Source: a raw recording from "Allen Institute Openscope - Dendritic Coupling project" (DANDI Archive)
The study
Awake head-fixed mice expressing GCaMP6f in layer 2/3 or layer 5 pyramidal neurons watch Gabor sequences and natural movies, free to run on a wheel. Two depths of a visual area are imaged at once to ask whether coupling between apical dendrites and cell bodies depends on how well visual input matches predictions.

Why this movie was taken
One of many recordings, not chosen for what it shows; movies play in their habitual forward direction. Female mouse 647715 (Rbp4-Cre;Camk2a-tTA;Ai93, 140 days), anteromedial visual area, layer 5 neurons; brightening reports calcium rises. Left: nominal depth 20 µm, aimed at apical dendrites. Right: 360 µm, aimed at cell bodies. Bright cells may ghost at the same spot in the other panel. Two-photon, 6.8 Hz, 2 raw frames averaged per movie frame (about 0.3 s), smoothed, 3-frame running mean, so fast events are blurred. Motion-corrected by the authors; contrast fixed but set separately per panel. Scale not recorded. Clip 0 to 39.56 s: 'flower' 0.7–9.7 and 10.7–19.7 s, 'Touch of Evil' 20.7–29.7 and 30.7–39.6 s, blank screen for 1 s between movies. Recorded running speed 0 cm/s throughout.

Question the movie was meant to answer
Which structures in each plane change brightness, when relative to the movies and blanks, and do changes in the two planes coincide?

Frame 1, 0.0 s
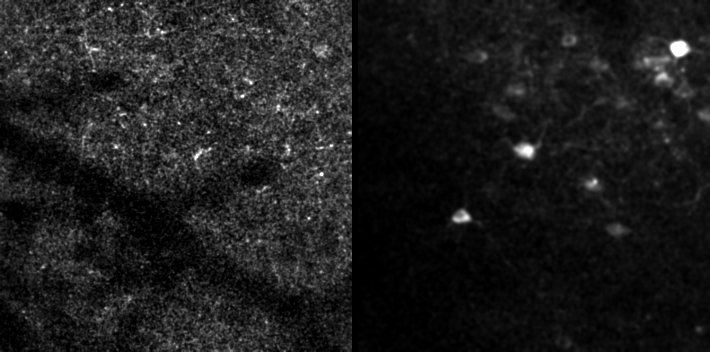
This is the anteromedial visual area of an awake, stationary mouse, with GCaMP6f in layer 5 pyramidal neurons. Each cell body sits deep in cortex, receives much of its input on basal dendrites, and sends an apical dendrite up to a tuft in layer 1, where long-range feedback arrives. Somatic spikes open voltage-gated calcium channels and can propagate back into the tuft, while strong tuft input can trigger dendritic calcium spikes that drive bursts at the soma. Imaging both depths asks how tightly these compartments are coupled as visual input changes.

The flower movie has not started, so this is a pre-movie baseline. In the deep plane a few somata stand out, some with proximal dendrites, among many dim neighbours; one dim cell is a ring because the indicator is largely excluded from its nucleus. The brightest soma is filled and saturated, so its further calcium rises could be hidden. High expression, raised resting calcium or recent spiking could each explain such brightness, and one frame cannot separate them. The superficial plane holds scattered puncta and short segments, probably tuft branches crossing the focal plane, interrupted by dark bands that are probably blood vessels. No tuft can yet be assigned to a soma.

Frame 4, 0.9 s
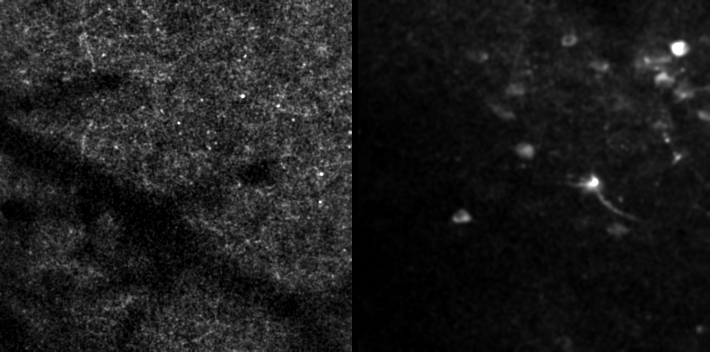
One layer 5 neuron is probably firing a burst while others recover from earlier activity. In the active cell, the soma, short processes and one long process brighten together, as expected when spikes open calcium channels in the soma and invade its neurites. The long process could be a dendrite or an axon. The rise is first seen at 0.6 s, but temporal averaging spreads it earlier; its shape fits a step near 0.9 s, about 0.2 s after the flower movie starts. A fast visual response is therefore possible, though one showing cannot establish it. A small branched process and a dim soma near the saturated cell also brighten late.

The central soma loses about half its signal and its dendrite fades, so its baseline brightness largely reflected an earlier calcium rise, probably from spiking, rather than high expression alone. The cell to its left dims slightly less, and the saturated cell also begins to dim.

In the superficial plane, a segment and several puncta fade over the same interval as the central soma. The segment lies only a soma-width or two to the side of that cell and could belong to its tuft, but one coincidence cannot establish that. No clear superficial rise accompanies the active soma; its tuft may lie outside this plane.

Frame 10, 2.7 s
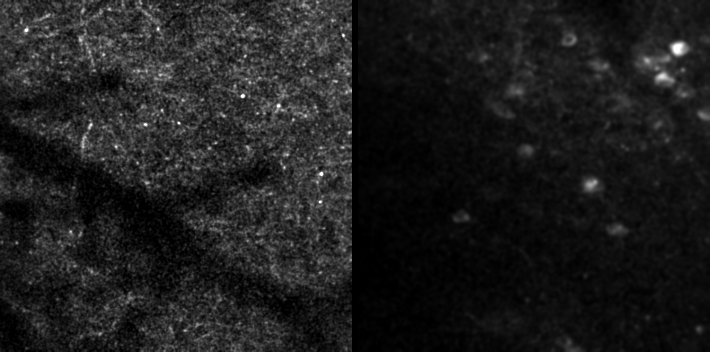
The burst in the active layer 5 neuron ends and its calcium is cleared. The soma and its processes stay bright to about 1.5 s; the long process is nearly lost by 2.1 s while the soma still glows at 2.7 s, probably because a thin neurite extrudes calcium faster, having more membrane per volume. The small branched process peaks near 1.2 s and fades too. The left soma keeps recovering; the central soma makes a small second rise at 1.5–1.8 s, then fades.

In layer 1, two neighbouring branches light up at about 1.2 s, peak at 1.5–1.8 s and are almost gone by 2.4 s, probably a dendritic calcium event. They overlap the active soma's burst but rise roughly 0.3–0.6 s later. Backpropagation takes milliseconds, so the first spikes probably did not trigger them; they may belong to another neuron. Their time course is closer to the central soma's small second rise, but one match does not show a shared cell. A different superficial segment brightens from 2.1 s as the burster's soma declines.

The dim soma beside the saturated cell is lit only from 0.9 to 1.5 s and has dropped back by 1.8 s, while the saturated cell keeps dimming. These rises follow flower onset, but only the second showing can test visual drive.

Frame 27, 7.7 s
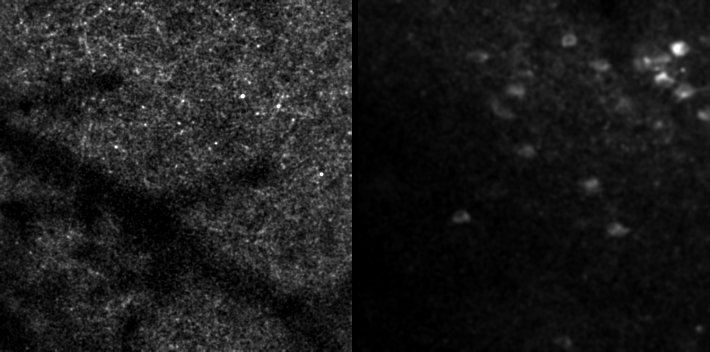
The same layer 5 neuron fires again before its first calcium load has cleared. Its soma and long process are bright at 3.5 and 4.4 s; the process is nearly gone by 5.3 s while the soma declines until 7.7 s, the same order of recovery as before. This burst comes well after flower onset, so movie onset alone cannot explain the neuron's firing; later scenes or internal drive could.

A small branched process and a nearby punctum to one side of this soma rise and fall with it. They are probably neurites of the same cell leaving and re-entering the plane, though a co-active neighbour is possible. A separate deep punctum, far from this soma, brightens from about 3.8 s, peaks near 5.0 s and is gone by 6.2 s, probably another cell's neurite.

In layer 1, the segment already lit at 2.7 s persists weakly to about 5.9 s, then fades. It neither starts nor ends with this burst, which argues against simple one-to-one coupling. No clear superficial event matches the burst.

Another soma below the saturated cell brightens from about 6.8 s with a thin process, peaks near 7.4 s and is already declining at 7.7 s, probably separate spiking.

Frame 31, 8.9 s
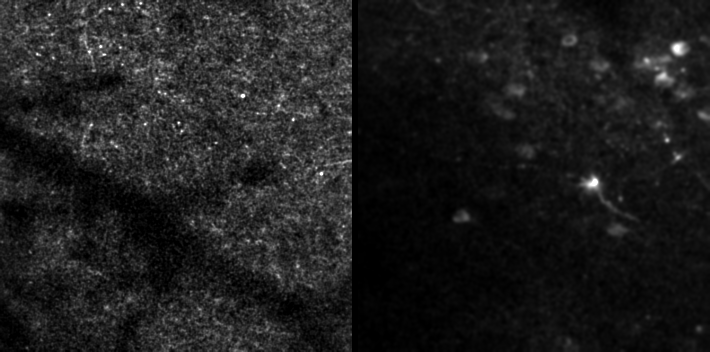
The same layer 5 neuron fires a third burst. Its soma, short processes and long process rise together from about 8.3 s and are brightest at 8.6–8.9 s. Temporal averaging can stretch one step of calcium entry into a gradual climb, so this rise does not show that spikes were still being added. It begins about 7.6–7.9 s into the flower movie; a rise near 18.3–18.6 s in the second showing would favour scene-locked drive over internal drive.

The nearby branched process and its punctum light up at the same time for the third burst, which strengthens the case that they belong to this cell, though a co-active partner remains possible.

In layer 1, a long branch that was already faintly visible becomes clearer from 8.3 s, and puncta beside it appear by 8.6–8.9 s. A separate segment brightens from about 8.6 s. These overlap the burst better than the superficial activity did last time, but neither can be traced to this soma.

The neuron below the saturated cell dims by 8.3 s, ending its own separate event as this burst begins.

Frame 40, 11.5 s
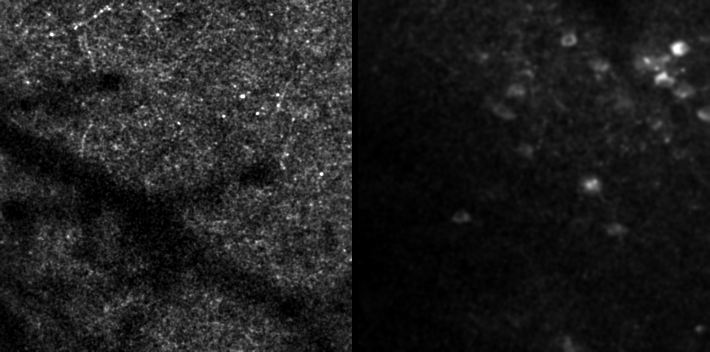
The same layer 5 neuron fires a fourth burst before clearing the third. Its soma and long process dim by 9.4 s, then rebound together at 9.7–10.0 s, joined again by the branched process and punctum. This straddles the flower movie's end, but earlier mid-movie bursts make an offset response only one possibility. Recovery follows the usual order: the long process is almost gone by 10.6 s while the soma still glows at 11.2 s.

The flower restarts at 10.7 s, yet this soma keeps declining through 11.5 s. Its first burst was therefore probably not a reliable response to movie onset, although adaptation or post-burst suppression could mask one.

In layer 1, a branch emerges at about 10.0 s, during the blank, builds gradually and is brightest at 10.9–11.5 s as the soma fades. It appears to join the long branch seen earlier, so one dendrite may be recruiting more of its arbor. A separate segment strengthens by 11.2 s. These delayed events do not mirror the soma's calcium and probably belong to other neurons, though local input to its own tuft remains possible.

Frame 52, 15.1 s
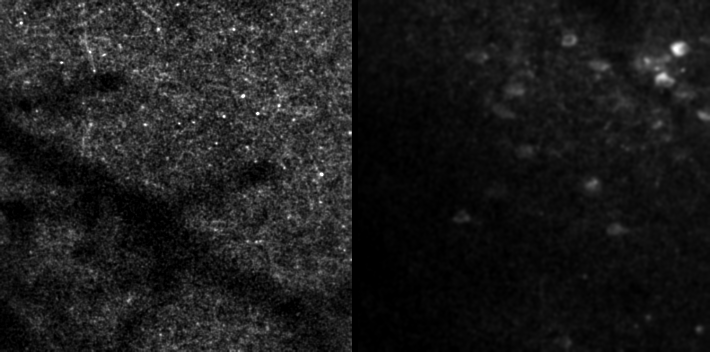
The repeatedly bursting layer 5 neuron stays quiet: its remaining calcium is cleared, with no new rise in its soma or long process. Its second burst, lit at 3.5 and 4.4 s, would recur near 13.5 to 14.4 s if the same flower scenes drove it reliably. No comparable burst does, and a calcium load lasting seconds would be hard to miss. That weakens a fixed scene-locked response for that burst, although suppression after four bursts or a change in arousal remains possible.

Other cells act briefly. An elongated structure beside the saturated soma brightens only at 13.0 to 13.6 s. The deep punctum active near 5 s lights twice, at 12.7 to 13.3 s and again at about 14.2 s, and is fading by 15.1 s; it is probably a neurite in cross-section.

In layer 1, the upper-edge segment goes dark by 12.1 s and the long branch loses its lower part, then most of the rest. A short segment beyond the large vessel lights up at 12.1 to 12.7 s, just before the punctum's first pulse, but the punctum's second pulse has no such partner, so they show no clear pairing.

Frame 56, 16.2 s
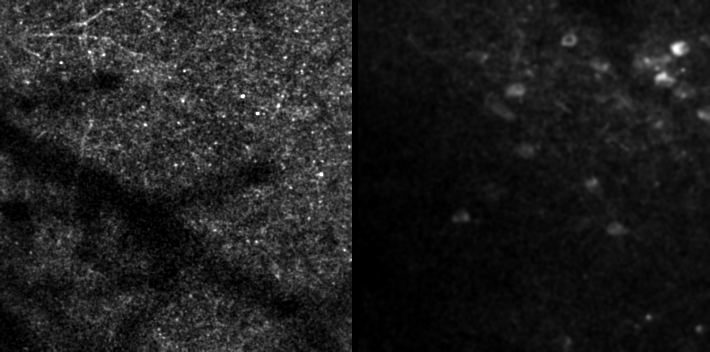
One layer 5 neuron probably becomes active together with a tuft event in layer 1, the closest pairing of the two depths so far. A soma in the upper middle of the deep plane brightens from about 15.6 s to roughly one and a half times its earlier level, and a faint process above it is visible by 15.9 s. An elongated neighbour, a soma farther away and the central soma also strengthen, but modestly, as they leave a dim spell near 15 s that many cells share. Movement through focus could explain those smaller rises, though not easily the larger one, since the saturated cell and its bright neighbour stay steady.

In layer 1, diagonal branches near the upper edge emerge at 15.6–15.9 s. By 16.2 s a long crossing branch has joined them, probably as calcium enters much of an arbor. This could be backpropagating spikes, dendritic spikes or input shared by several cells. Blurred onsets hide their order, and no tuft can be traced to a soma. A slight focal shift could contribute, but many superficial puncta stay steady.

This starts about 4.9 s into the second flower showing. No matching event was noted near 5.6 s in the first, giving little support for scene-locked drive.

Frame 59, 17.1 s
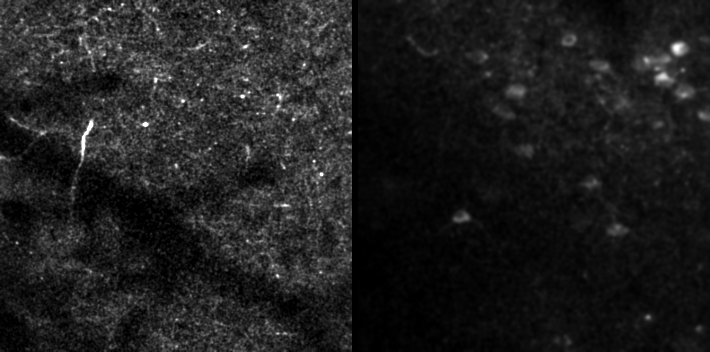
A layer 1 dendrite is probably undergoing a large calcium event, distinct from the tuft event above it. The process beside the large vessel is faint through 16.5 s, saturates by 16.8 s and remains bright at 17.1 s, with a dimmer continuation across the vessel. Branches to one side and a nearby punctum strengthen too, while the earlier crossing branch largely fades. A dendritic calcium spike or back-propagating burst could produce the bright segment.

In the deep plane, an isolated soma on the sparsely labelled side and a curved neurite farther away also brighten by 16.8–17.1 s. Their timing overlaps the dendritic event within the blur, but no path links them. The process above the upper-middle soma fades meanwhile.

Several superficial puncta swap in and out, so a small focal shift may exaggerate these changes. No comparable bright dendrite was noted near 6.8 s in the first showing, weakening a scene-locked explanation.

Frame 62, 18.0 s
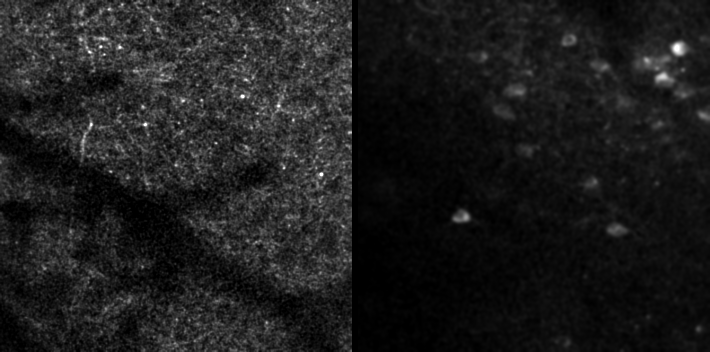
The bright layer 1 dendrite loses most of its signal, but calcium clearance may be only part of the reason. It stays near saturation through 17.7 s, then is much dimmer by 18.0 s, when its continuation across the vessel and the branches to one side are barely visible. Clipping could have hidden an earlier decline. However, unrelated segments and puncta weaken in the same step while others emerge, so tissue probably also shifted through the focal plane. That makes my earlier calcium-event reading less secure: movement into focus could have contributed to the rapid appearance too.

In layer 5, the isolated soma brightens further to 17.4–17.7 s and remains bright as the dendrite fades. A recent burst with slower somatic clearance could explain this, but does not show that the two belong together. The curved neurite disappears, and some somata dim while another strengthens, which could also include refocusing.

The repeatedly bursting neuron shows no clear new burst by 18.0 s, just before the 18.2 s comparison point.

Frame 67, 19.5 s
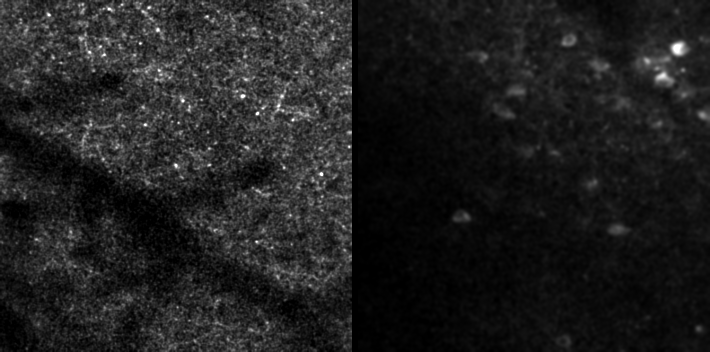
Layer 5 is mostly recovering, while a different piece of layer 1 becomes active. The isolated soma on the sparsely labelled side loses much of its signal by about 18.3–18.6 s, then holds as a dim ring. Calcium clearance toward baseline after a brief burst would explain this, although slight refocusing could sharpen the drop. The dendrite beside the large vessel is back to its resting level by 18.3 s, slightly before the soma, so the two recoveries nearly overlap without showing a shared cell.

The repeatedly bursting neuron shows no clear burst around 18.2 s or through 19.5 s. Its third burst therefore did not recur with the same flower scenes, which favours internal state or changing responsiveness over fixed scene drive.

In layer 1, a short segment strengthens from about 18.9 s, and by 19.5 s a beaded side branch stands out beside it, together forming a fork. This is probably calcium entering a local dendritic branch, with no clear deep partner. Several puncta change together, so slow movement through focus could contribute.

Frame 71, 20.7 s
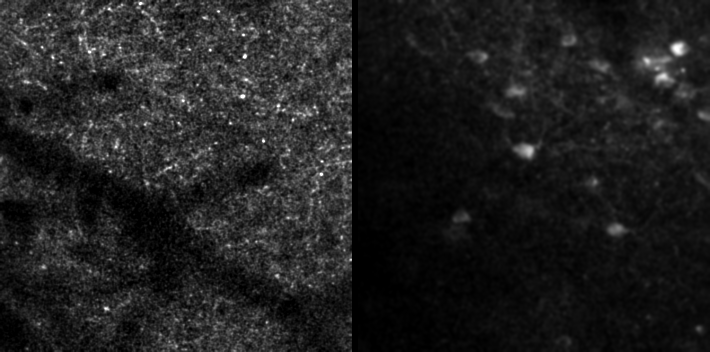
The central layer 5 neuron, which was recovering when the clip began, is probably starting a new burst. Its soma is barely above its neighbours at 19.8 s, strengthens at 20.1 s, then climbs steeply through 20.7 s as two short processes appear, consistent with spike-driven calcium entry into soma and proximal dendrites. The rise begins in the blank (19.7–20.7 s), so "Touch of Evil" did not start it. A response to flower offset or internal drive could. The repeatedly bursting neuron stays dim. A soma below the central one and another above it strengthen more modestly.

Tissue probably also moved through focus. From 20.1 s, dark vessel-like profiles sharpen in layer 1, which calcium cannot explain, while faint deep neurites emerge and several other somata brighten in one shared step. The central soma's continued rise outpaces these changes, so refocusing alone is unlikely to explain it.

In layer 1, the forked branch persists to 20.1 s and then largely disappears, while branches near the upper edge strengthen. They overlap the deep burst, but the shift leaves coupling unproven.

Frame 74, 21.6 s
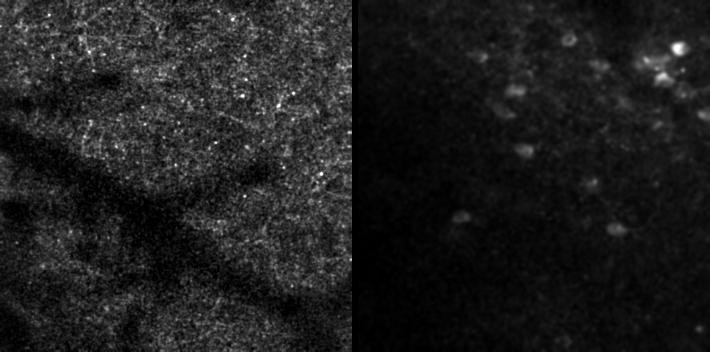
The central layer 5 neuron completes a brief burst and clears most of its calcium. Its soma is brightest near 21.0 s, about three times its resting level, is still bright at 21.3 s and has lost most of the gain by 21.6 s. Several other somata share a smaller, flat step centred on 20.7 s that ends by 21.3 s, as expected when tissue moves briefly through focus; fine deep neurites and small vessel-like profiles in layer 1 blur again at the same time. The central soma climbs further, peaks later and declines more gradually than that shared step, so a real calcium rise remains the better reading.

In layer 1, a short segment above the vessel fork is bright to 21.3 s and nearly lost at 21.6 s, matching the soma. A second segment roughly in line with it, which faded with this same soma at the start of the clip, faintly brightens again at 20.7–21.0 s. Both lie within a soma-width or two of the cell's position, where its apical tuft could be. They may be its tuft, though shared motion could produce part of the match. Another branch strengthens farther from the vessel at 21.3–21.6 s without a clear deep partner.

"Touch of Evil" starts at 20.7 s, but no widespread layer 5 response outlasts the brief shift.

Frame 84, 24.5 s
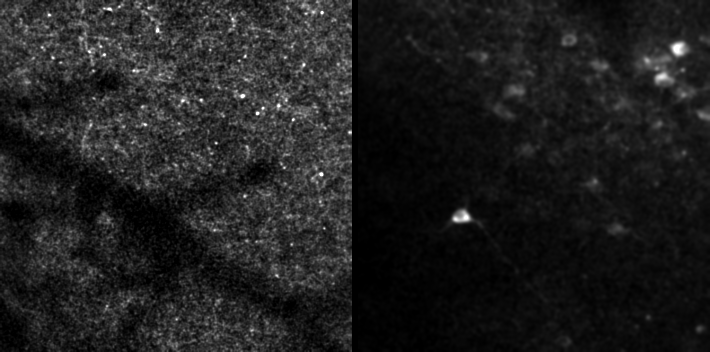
The isolated layer 5 neuron on the sparsely labelled side fires a strong burst while most other cells stay quiet. Its soma is dim through 23.9 s, but by 24.5 s it is brilliant, with short processes and one long process lit as well. Spike-driven calcium entry fits this much better than refocusing, because other somata do not brighten with it. It is not the neuron that burst repeatedly in the first flower showing, which remains dim; it is the cell that was bright at the start and active again near 17.5 s. The rise begins 3.2–3.8 s into "Touch of Evil", so scene-locked drive would predict another near 33.2–33.8 s.

The central soma is back at its resting level by about 22.7 s.

In layer 1, the short segment above the vessel fork lights again at 22.1–22.7 s, is gone by 23.0 s and returns weakly at 23.6–24.2 s, now without the central soma, which weakens their pairing. A branch at the upper edge appears briefly around 23.0 s. These precede the burst; during it, the dim spot at this soma's position in the superficial plane is probably optical crosstalk, and no clear dendritic event accompanies it. The tuft may lie outside this plane, or the spikes may not have reached it: in primary visual cortex about 40% of somatic calcium events attenuate before the tuft (PMC6974354).

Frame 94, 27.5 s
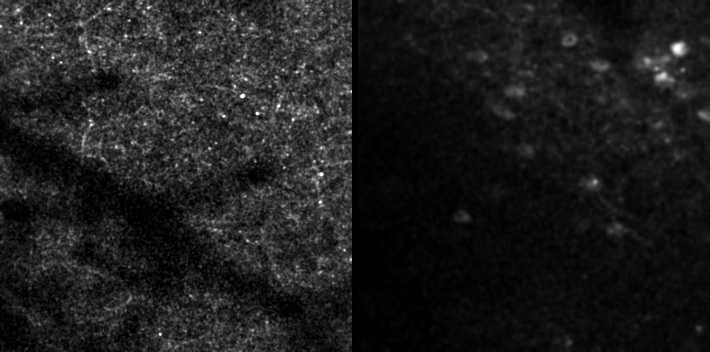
The isolated layer 5 neuron stops adding calcium and recovers quickly. Its soma is brightest near 24.8 s, still bright at 25.4 s, and close to its resting dimness by 26.3 s. Its long process is already nearly lost by 25.4 s, so this second cell repeats the order of neurite before soma.

Other cells now take over. An elongated soma brightens at 25.4–26.0 s and subsides. The neuron that burst repeatedly in the first flower showing rises modestly from 26.0 s, to about one and a half times its resting level, with its thin process visible, and stays up at 27.5 s. This is far smaller than its earlier bursts and probably reflects fewer spikes.

In layer 1, two neighbouring branches at the edge of the field light up at 26.6–27.2 s and fade by 27.5 s, after the isolated cell's burst has largely cleared. They are therefore unlikely to reflect its backpropagating spikes. They are the same pair that lit at 1.2–1.8 s, and both times the repeat burster had risen some 0.6 s earlier. That makes a link worth testing, but the pair stayed dark during that neuron's later flower bursts, and a curved deep neurite comes and goes with it now, so shared motion may contribute.

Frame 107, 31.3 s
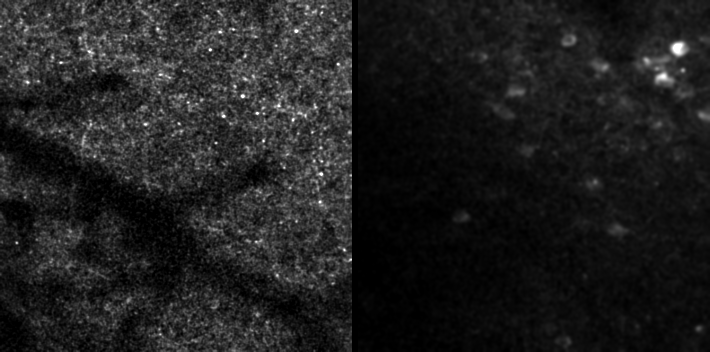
Layer 5 falls largely quiet as the early burster clears the calcium from its last, small event. Its soma loses much of its added signal by 28.0–28.6 s and then stays dim, while its thin process is mostly lost by 28.0 s and only faintly discernible later. The isolated neuron does not fire a clear new burst either.

This quiet spans the end of "Touch of Evil" at 29.7 s, the blank, and its restart at 30.7 s. No obvious layer 5 burst follows the offset, so movie offset alone does not reliably drive these cells. The saturated cell and its bright neighbour strengthen by a fifth or less at 30.4–31.3 s, starting before the restart, and a ring-shaped cell nearby rises with them; a small focal shift fits this as well as activity does. With only 0.6 s of the second showing seen, a slower onset response remains possible; sparse spikes could also go undetected (PMC8060029).

In layer 1, several bright puncta hold steady, probably small neurites with high resting fluorescence rather than repeated calcium events. Faint branches beside the vessels weaken and reappear without a deep partner, and slight focal movement could explain that. Quiet somata with no sustained tuft event fit weak activity at both depths, but cannot test coupling.

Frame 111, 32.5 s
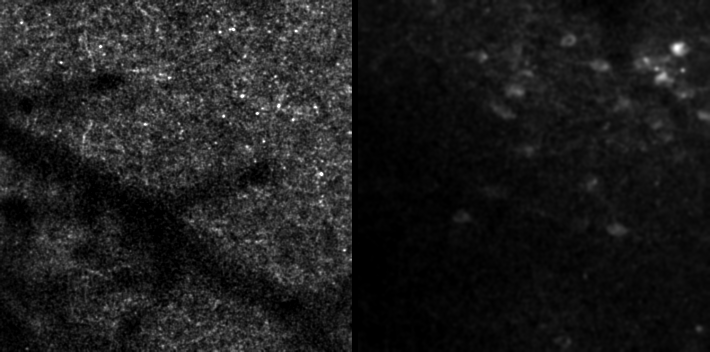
Layer 5 stays without an obvious burst through the first 1.8 s of the second "Touch of Evil" showing, making a strong, shared onset response unlikely. The isolated neuron remains a dim ring, and the early burster shows no sustained new rise. The isolated cell's large burst began 3.2–3.8 s into the first showing, so its 33.2–33.8 s comparison is still to come.

The clearest change by 32.5 s is probably tissue moving through focus. The saturated soma, its bright neighbour and the nearby ring-shaped cell dim together by roughly a fifth as fine deep neurites emerge, while a small round vessel profile sharpens in layer 1. A similar combination appeared near 20.1 s. A soma in the upper deep plane brightens modestly, but this shift could explain it without spiking.

In layer 1, a beaded stretch fades from 31.6 to 32.2 s as a punctum with a short process beside it strengthens. Local calcium could contribute, but movement may swap one neurite for another, so neither change establishes coupling between depths.

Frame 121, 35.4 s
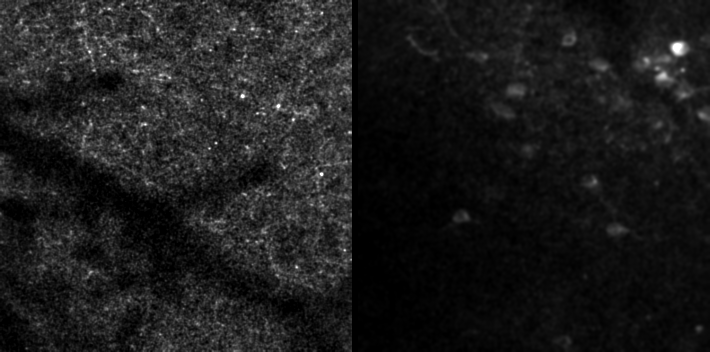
The isolated layer 5 neuron does not repeat its strong "Touch of Evil" burst. Its soma stays a dim ring through the 33.2–33.8 s comparison and beyond, strengthening only slightly by 35.4 s. At the matching time in the first showing it was brilliant, so the same scenes do not drive it reliably; internal state, adaptation or sparse, variable firing are better candidates.

Tissue probably stayed displaced in depth from about 32 s until 35.1 s: the saturated soma, its neighbour and the ring-shaped cell remain dim throughout. The isolated soma lost only about a tenth of its resting signal, so a comparable burst would still have shown. By 35.4 s the focus has probably moved back. Several deep somata sharpen together, a curved neurite and a long fine process emerge from about 34.8 s, and the saturated soma brightens, while many layer 1 puncta fade. So many changes at both depths are hard to read as coupled activity.

The more plausible dendritic event comes earlier: the layer 1 segment beside the large vessel strengthens a little at 32.5–33.7 s, then fades, with no layer 5 soma clearly brightening alongside it. Local dendritic calcium could produce this, or its soma may lie outside the deep plane; the displacement could also contribute.

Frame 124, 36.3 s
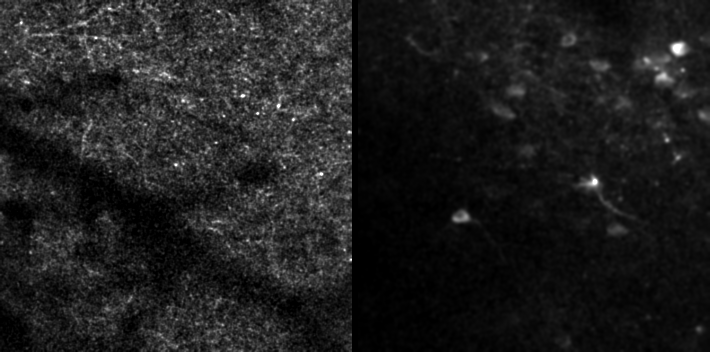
Two layer 5 neurons probably spike together as a tuft event develops in layer 1. The early burster, near the middle of the deep plane, begins rising at about 35.7 s and is brilliant by 36.0–36.3 s, with short processes and its long curved one. The branched process and punctum that lit with it in the flower movie reappear, confirming that they act with this cell. The isolated soma on the sparsely labelled side strengthens from 36.0 s, with a faint process. The soma below the first stays dim, so neither a uniform gain change nor refocusing alone explains this.

The same neuron rose modestly from 26.0 s, so both rises begin about 5.3–5.6 s into "Touch of Evil". Scene-locked drive with variable strength becomes plausible, as natural movies in mouse visual cortex often evoke brief episodes fixed in time but variable in gain (PMC8397750), though two rises could match by chance.

In layer 1, crossing branches near the upper edge become clear only by 36.3 s, after the soma. They are the same branches that lit at 16.2 s, when this neuron was quiet. Vessel profiles also sharpen, so motion may contribute and coupling remains unproven.

